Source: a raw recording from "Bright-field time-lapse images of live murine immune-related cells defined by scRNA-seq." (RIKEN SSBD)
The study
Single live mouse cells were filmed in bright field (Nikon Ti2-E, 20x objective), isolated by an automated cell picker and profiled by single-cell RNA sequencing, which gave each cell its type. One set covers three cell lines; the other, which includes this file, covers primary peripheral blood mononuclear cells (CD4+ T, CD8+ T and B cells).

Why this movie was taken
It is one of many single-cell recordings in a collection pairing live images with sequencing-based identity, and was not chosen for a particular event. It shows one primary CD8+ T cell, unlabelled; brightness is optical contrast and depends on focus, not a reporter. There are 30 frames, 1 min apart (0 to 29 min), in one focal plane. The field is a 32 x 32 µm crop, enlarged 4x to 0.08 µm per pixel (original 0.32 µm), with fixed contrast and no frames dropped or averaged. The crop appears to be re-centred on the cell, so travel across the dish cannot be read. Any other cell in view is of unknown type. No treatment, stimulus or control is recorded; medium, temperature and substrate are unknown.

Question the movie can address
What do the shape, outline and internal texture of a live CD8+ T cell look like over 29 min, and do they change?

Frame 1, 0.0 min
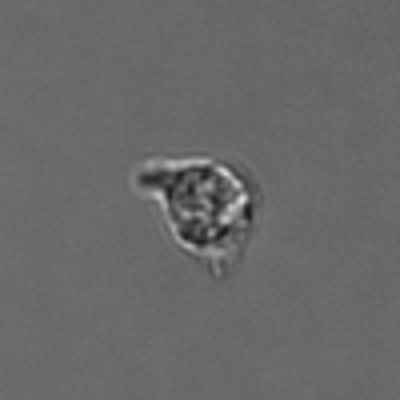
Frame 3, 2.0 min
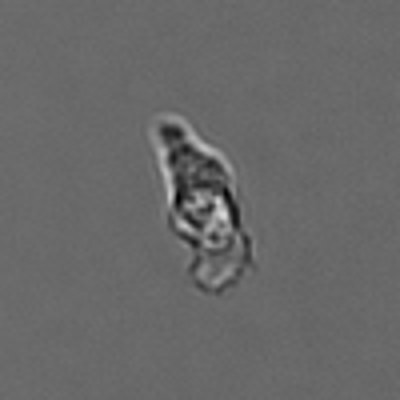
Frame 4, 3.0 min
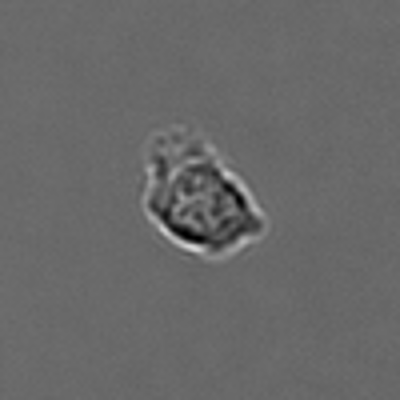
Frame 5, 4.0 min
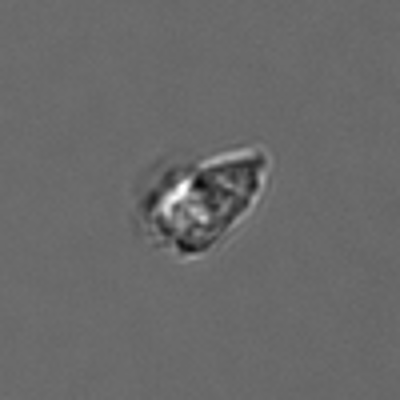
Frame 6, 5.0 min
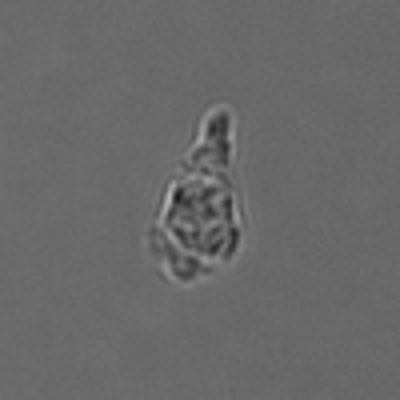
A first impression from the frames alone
The T cell keeps returning to one heading: wide turns occur only early, and from 7 min its front stays within one half-plane. The dense tail points into the same half of the field in almost every frame. The clear exceptions are 0, 3 and 6 min, with 4 min oblique. The cell regains its earlier heading after the near reversal at 3-4 min and after the side excursion at 6 min, then only tacks to either side of it until 29 min. The notes give about 15 µm/min for 29 min and a net travel of nearly 0.4 mm, so the path is roughly 90% straight. That is unexpectedly straight for a cell that rebuilds its front nearly every minute with no recorded guidance cue. Drift could straighten the path but would not by itself orient a front and tail. Inferred causes are an external bias (flow, gradient or surface texture; T cells on ICAM-1 are known to orient to flow) or an internal polarity memory.

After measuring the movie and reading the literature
One T cell keeps and regains its heading
One mouse killer T cell crawled about 0.38 mm in 29 minutes on a nearly straight course, mostly under its own power, and its course happens to match the way a round cell on the same plate drifts; whether anything steered it could not be tested.

What could not be tested comes first: whether anything steers this cell. No other movie opened holds a second stable crawler (0 of 5), and flow, tilt and the dish frame are unrecorded.

The cell is a classic hand-mirror T cell, with a dense narrow tail and a thin front rebuilt nearly every minute. Its front lies within 90 degrees of one direction in 29 of 30 frames; only 3 min is a true reversal, and from 7 min all 23 frames lie within 53 degrees. The observation stands, with milder exceptions.

A faint fixed background pattern lets successive crops be registered. The cell covered 443 um, 381 um net, at 15.3 um/min, straightness 0.86. The pattern is shared between plates, so it is optical and paths are in the camera frame. Crops match by translation alone, so cropping did not create the heading.

Other cells move too. A round CD8+ cell on the same plate moves at 7.8 um/min towards 77 degrees; 5 of 6 other cells end down or down-right, one stays put. A neighbour sat still while p8_17 moved about 13 um in 2 min, so stage drift is unlikely. Convection or a slight tilt acting on loose cells is inferred.

The crawler is mainly self-powered. Sideways slip against that drift has slope 0.04, where carriage predicts 1, and its velocity is 16 um/min along its axis with no detectable added drift. Measured against the axis at the start or end of each step, the slopes are 1.02 and 0.38, which seems contrary; simulation shows such lag inflates them, to 0.91 and 0.61 with no drift and 1.50 and 1.35 with full drift. Full carriage is disfavoured; partial carriage is open.

Its heading is more clustered than a random-turn walk allows (axis p 0.0015 even with angle noise; movement p 0.009), but this rests on one early recovery: from 7 min movement is ordinary persistence (p 0.17). The heading agrees with the drift within 6 degrees, a comparison made afterwards on one cell. Against a common cue, p8_69 on the same plate steps up-drift in 6 of 29 min and nets 97 um up-drift once drift is subtracted. I rate intrinsic persistence (PMC7237209) slightly above external bias.

The nearest known result is downstream orientation of rear-attached T cells under imposed flow (PMC8058417); the sign agrees, the conditions do not. Residual drift washing away loose naive T cells is noted in PMC10562802. What is new is only this one uncontrolled case.

Decisive test: several polarised cells on one plate, imaged again after rotating the plate, with stuck debris as reference.

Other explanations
1. Intrinsic persistence, possibly with zigzag memory, no cue (about 50%). For: fast T cells go straighter (PMC7237209); zigzag turning raises persistence (PMC3110194); from 7 min movement fits a persistent walk (p 0.17; restoring p 0.18). Against: recovery of the heading after 3-6 min; agreement with plate drift. Zigzag itself is unproven: axis turns are anticorrelated (-0.36), which angle noise also gives, and movement turns are not (0.04).
2. Passive carriage straightening the path (<10% in full; partial carriage open). For: 5 of 6 other cells move the same general way; subtracting the drift lowers straightness to 0.57 (p 0.07) and headings to R 0.60 (p 0.04); start-of-step axis slope 1.02. Against: mid-step slope 0.04; the drift-added simulation predicts higher slopes in all three versions.
3. Stage drift (<5% as main cause). For: the pattern is camera-fixed and would not reveal it; out-of-focus spots do not settle it. Against: p8_17's neighbour moved about 1 um in 2 min while p8_17 moved about 13 um (1 pair, 2 min); p1_15 net 4 um over 23 min; p1_23 net 1 um; main and p8_17 steps uncorrelated after detrending (0.04), though main and p8_69 give 0.50 raw, 0.36 detrended.
4. Chemical gradient or surface texture: not testable.
5. Upstream orientation on ICAM-1 (first reader): wrong sign, if the round-cell drift shows flow; the front faces down-drift. A downstream wind vane has the right sign but is untested.

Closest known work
Nearest: PMC8058417 (opened by keyword). Effector human T cells under imposed flow are bistable; rear attached and front detached gives downstream orientation. Same: tail up-drift, front down-drift. Differs: imposed flow, defined ligands, activated human cells, many cells. Left as new: only a single recording in which a self-powered mouse blood CD8+ T cell holds the direction of a weak drift with no imposed flow; steering is untested.
PMC10562802 (opened by keyword): naive T cells migrate randomly with CCL21, attach intermittently to ICAM-1, and residual drifts wash away weakly adherent cells. Same: loose cells drift, attached ones crawl. Differs: human, chemokine present.
PMC7237209 (opened by keyword): faster T cells go straighter. Same: fast, straight. Differs: in vivo, populations.
PMC3110194 (opened by keyword): zigzag turns sustain a course without a cue. Differs: microglia and Dictyostelium; zigzag not shown here.
PMC6527389, PMC10651737, PMC13741953 (abstracts only): upstream on ICAM-1, and in PMC6527389 downstream on VCAM-1, under flow.

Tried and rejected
Could the data handling produce it? The crop is re-centred but not rotated as far as can be seen (background patterns match by pure translation), so headings are preserved; there is no projection or averaging, and no frames were dropped. Re-centring hides travel, which the fixed pattern restores, in the camera frame only. 1-min sampling smooths real turns and makes axis-to-movement lag matter. The movie was not picked for this event, but the finding was picked from it afterwards.
Drift subtraction as proposed: straightness 0.57, not justified if the cell is not carried. Start- and end-axis fits: biased upward, see simulation. Out-of-focus spots as dish markers: still within 0.7 um in main, p4_27 and p8_17, but possibly optics or debris; no overlap with another movie to check. Speed against elongation in other cells: -0.30 to 0.26. Neighbour template at p8_17 frame 4 failed at the crop edge.

